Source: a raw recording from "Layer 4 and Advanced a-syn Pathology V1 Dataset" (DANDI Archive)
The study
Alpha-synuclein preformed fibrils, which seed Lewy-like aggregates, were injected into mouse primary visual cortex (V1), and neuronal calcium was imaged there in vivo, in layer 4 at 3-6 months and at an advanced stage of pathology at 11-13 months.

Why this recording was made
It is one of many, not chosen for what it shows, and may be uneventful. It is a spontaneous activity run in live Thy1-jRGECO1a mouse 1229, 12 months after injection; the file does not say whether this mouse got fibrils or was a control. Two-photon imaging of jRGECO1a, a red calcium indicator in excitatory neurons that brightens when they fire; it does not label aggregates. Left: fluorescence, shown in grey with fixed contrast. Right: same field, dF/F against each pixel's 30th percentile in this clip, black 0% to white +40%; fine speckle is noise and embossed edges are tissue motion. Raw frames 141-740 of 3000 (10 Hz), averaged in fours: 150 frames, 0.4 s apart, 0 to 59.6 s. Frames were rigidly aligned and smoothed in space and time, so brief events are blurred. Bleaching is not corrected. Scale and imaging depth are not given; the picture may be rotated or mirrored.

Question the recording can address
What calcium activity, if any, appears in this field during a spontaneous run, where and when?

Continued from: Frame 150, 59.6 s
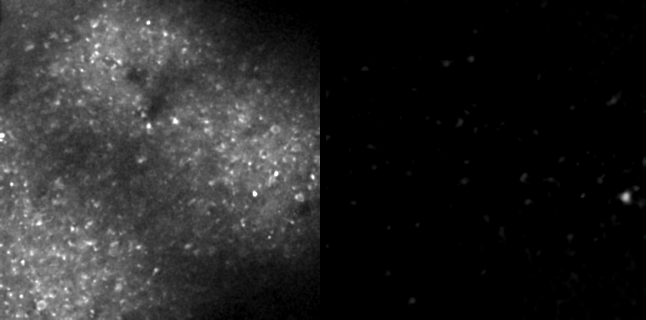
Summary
Excitatory neurons in this V1 field alternate between brief shared bouts and quiet. When they spike, calcium enters and jRGECO1a brightens; as firing stops, calcium is cleared and the signal fades within a few tenths of a second in comparable mice (PMC6181368), longer in this smoothed movie. Neuropil, the mesh of dendrites and axons, rises with most bouts, probably reporting shared synaptic drive that makes only some neurons fire strongly.

The clip opens on a fading bout (0.0 to 0.8 s). Others peak near 1.6, 4, 6, 19.6, 23.6, 25.6, 31.2, 34.4, 39.6 and 46 s, with a long one from 8.8 to about 12 s that fades slowly and revives at 15.2 s. Lulls separate them, as deep as those at 8.0, 18.0, 26.8, 38.0 and 48.8 s. Active cells change between and within bouts. A neuron sometimes precedes the neuropil (2.8, 33.6, 42.8 s); elsewhere neuropil recovers first (18.8 s) or together with the first cells (8.4 s). After 42 s, shared activity is weaker and more regional, with a diffuse recovery at 57.2 s. The clip ends nearly silent, except for one neuron firing strongly near the right edge (59.6 s).

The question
The movie answers this largely. It clearly shows sparse somatic transients scattered on both sides of the vessel shadow (0.0, 19.2 s), neuropil rises during bouts (8.8, 25.6, 39.6 s), and strong firing with little shared signal (17.2, 38.0, 59.6 s). The diffuse swings are probably calcium: stable bright points, likely lysosomal indicator, keep their contrast as the surrounding tissue dims, so changes in light, blood volume or large focus shifts explain little of them. Movement does intrude near 32 to 34 and 51.6 s. From first to last 8 s the tissue loses about 14% of its fluorescence and the bright points only about 4%. Uniform bleaching would not do this, but lysosomal indicator may bleach differently. Another clip from early in a run in this mouse also falls, by about 12%, while one from late in a run does not, so bleaching or settling at the start of a run remains possible and a true decline in activity is not established. Averaging hides spike timing and brief events, while dim regions cannot be called silent. Without treatment, behaviour or aggregate labelling, the clip cannot show an alpha-synuclein effect.

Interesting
1. Some neurons recur while the active set changes. Signals return at the same upper right site (0.0, 7.2, 19.2, 32.0 s), left-edge site (0.0, 19.2 s), bottom site (0.0, 32.0 s) and lower left site (1.6, 22.4, 36.4 s). They may be especially excitable or strongly connected. Recurrence is fairly certain, its cause is not. Extract cells across all 3000 frames and compare recurrence with time-shuffled activity.

2. One ring-shaped neuron near the right edge prefers the lulls. It fires at 17.2, 38.0 and 59.6 s, when the rest is quiet, and at 20.4 s just after a bout, and its signal runs opposite to the field-wide level (correlation about -0.5). In macaque V1 and V4, cells weakly coupled to local population activity are called soloists (PMC13171287); selective input, intrinsic bursting or a different preferred arousal state could explain this one. I am confident of the somatic signal, less so of the preference, from so few events, and not of the mechanism. Test with neuropil-corrected traces over the whole run alongside pupil and running records, then targeted patch recording.

3. A curved signal left of the vessel brightens in place (18.8 to 19.6 s) and disappears by 20.4 s. A shorter elongated signal had appeared at the same place at 4.4 to 4.8 s. It could be calcium entering a dendrite, locally or with a back-propagating spike. Recurrence at a fixed place makes real calcium likely; I am less sure that it is dendritic. Faster volumetric imaging with sparse labelling could trace it to a soma and exclude movement.

